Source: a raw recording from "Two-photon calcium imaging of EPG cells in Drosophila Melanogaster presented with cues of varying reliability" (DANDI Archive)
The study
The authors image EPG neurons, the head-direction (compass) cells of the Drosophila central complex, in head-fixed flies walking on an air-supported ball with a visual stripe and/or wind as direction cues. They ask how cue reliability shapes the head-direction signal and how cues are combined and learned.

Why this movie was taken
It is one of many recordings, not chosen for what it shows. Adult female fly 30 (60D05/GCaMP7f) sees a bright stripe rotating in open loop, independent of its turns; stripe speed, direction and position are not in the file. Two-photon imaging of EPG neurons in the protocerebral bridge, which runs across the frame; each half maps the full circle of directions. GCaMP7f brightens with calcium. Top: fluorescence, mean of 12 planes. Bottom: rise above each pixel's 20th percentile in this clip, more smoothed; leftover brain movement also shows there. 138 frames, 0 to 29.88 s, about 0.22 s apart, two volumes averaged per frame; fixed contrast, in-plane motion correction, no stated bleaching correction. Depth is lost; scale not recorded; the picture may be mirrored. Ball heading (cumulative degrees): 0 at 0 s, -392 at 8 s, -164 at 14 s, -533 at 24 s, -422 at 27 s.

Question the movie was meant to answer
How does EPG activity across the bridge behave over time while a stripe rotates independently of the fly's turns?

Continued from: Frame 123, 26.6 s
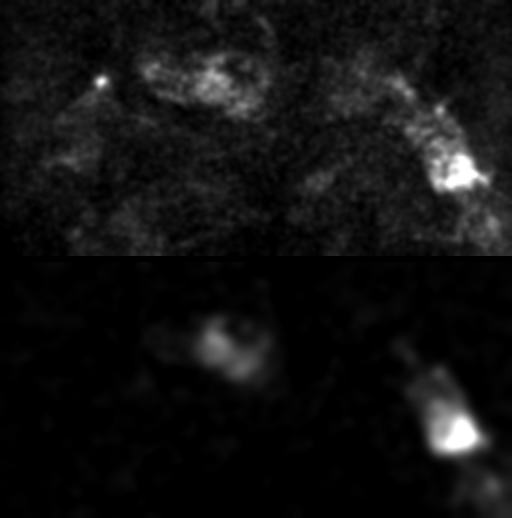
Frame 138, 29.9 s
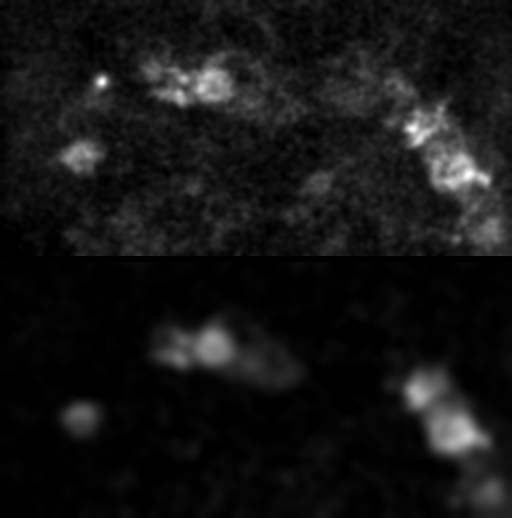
The compass bump creeps forward, then falls back, nearly repeating the sequence from 10.9 to 12.9 s about 17 s later. At 27.5 s trailing glomeruli flash on in both halves together and fade within about 0.4 s, so a first backward pull fails. Until 28.8 s, the first half's main patch weakens toward the midline while its outer end lights up, clearly by 28.4 s, as the second half's lateral group stays strong. From 29.2 s, trailing glomeruli regain calcium in both halves, more strongly by 29.9 s than in the first fall-back, as the lateral group dims. The outer end stays active, so the bump is now broad, with drive probably recruiting trailing wedges before inhibition has silenced the leading ones.

Recurrence at this position suggests a periodic cause, such as a repeated stripe event or a stretch where the visual drive is weak, or uneven ring connections. Self-motion is less easily blamed: the ball reversed at 8 and 24 s, four to five seconds before each fall-back, and the bump kept advancing in between. Turning after 27 s was not recorded. Diffuse fluorescence below the bridge jumps at 28.8 s, so brain movement or a change in the fly's state may accompany this episode, although no such jump marked the first.

The movie ends about one and two-thirds circuits from the start, without showing whether the bump recovers. Stripe control remains untested.

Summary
EPG neurons hold heading as one bump of activity in the ellipsoid body ring, which their axons copy into each half of the bridge. GCaMP7f showed two active groups shifting the same way across both halves, from trailing to leading glomeruli. In other work, local excitation and broad inhibition sustain such a bump; here they probably also produced the overlapping handovers. The bump drifted from about 1 s, held at 2.2 to 3.5 s and 5.9 to 7.2 s, and moved briskly near 7.9 s. Its copies became unequal by 9.8 s, and it fell back briefly at 12.0 to 12.9 s. It then wrapped from the ends of the map, returning near its starting position by 15.3 to 16.1 s. A second circuit followed, with a hold after 18.5 s, steps near 24.9 and 25.7 s, and another broadening and fall-back at 29.2 to 29.9 s, about one and two-thirds circuits from the start. The sequence repeated with a lag of about 17 s, an average drift near 21 degrees per second.

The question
The movie answers this partly. It clearly shows that EPG activity remains a localized, paired bump, which circles the map mostly in one direction with holds, steps and two brief reversals (0.0, 7.9, 15.3, 20.9 and 29.9 s). The bump did not track turns one-for-one: it held while the ball turned about 164 degrees (2 to 4 s), and it advanced about a quarter circle while the ball turned back 228 degrees (8 to 14 s). Second by second, bump and ball speeds were essentially uncorrelated. In a recording of the same fly with stripe and wind in closed loop, the bump followed the ball closely, and negative turns moved it in what is here the forward direction. Self-motion should therefore have pushed it backward at 8 to 14 s and 24 to 27 s, when it went forward. In another open-loop recording of this fly, the bump circled regularly every 1.9 s or so while the ball turned little. Together these make a steadily rotating stripe the likely main driver, but without its path this is not proved. The ball's own reversals, 16 s apart, may be responses to the stripe.

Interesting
1. The bump broadened and fell back at the same map position twice, about 17 s apart (12.9 and 29.9 s), with shorter paired flickers of trailing glomeruli at 11.3, 14.8 and 27.5 s. Visual drive may weaken there, for example if the display has a gap behind the fly, as some have (PMC5440168), or ring connections may be uneven. Reversed turning is less likely, because it began 4 to 5 s earlier. The recurrence is clear; the cause is uncertain. Aligning many circuits to stripe position and turning speed, at several stripe speeds, would separate these.

2. The copies became unequal at a similar position on both circuits (9.8 and 26.6 s), and the first half's outer end outshone its partner near the midline (14.4 s). I am fairly confident that this depends on position: the medial glomeruli have resting fluorescence close to background, and the bump is also weak there in the same fly's other open-loop recording. Labelling, cell number or depth could cause it, with alternating wedges adding to it. Imaging ring and bridge together, with a calcium-insensitive marker, would test it.

3. The bump often held, then stepped within about half a second (18.5 and 24.9 s), and similar steps came about 17 s earlier (1.3 and 7.9 s). Repeating at the same map positions, they probably reflect the stripe's motion or uneven sampling and connections of the ring rather than chance turns. That the network resists weak drive until leading wedges win remains a low-confidence idea. Smooth stripe rotation in darkened surroundings, with finely timed turning, would test it.

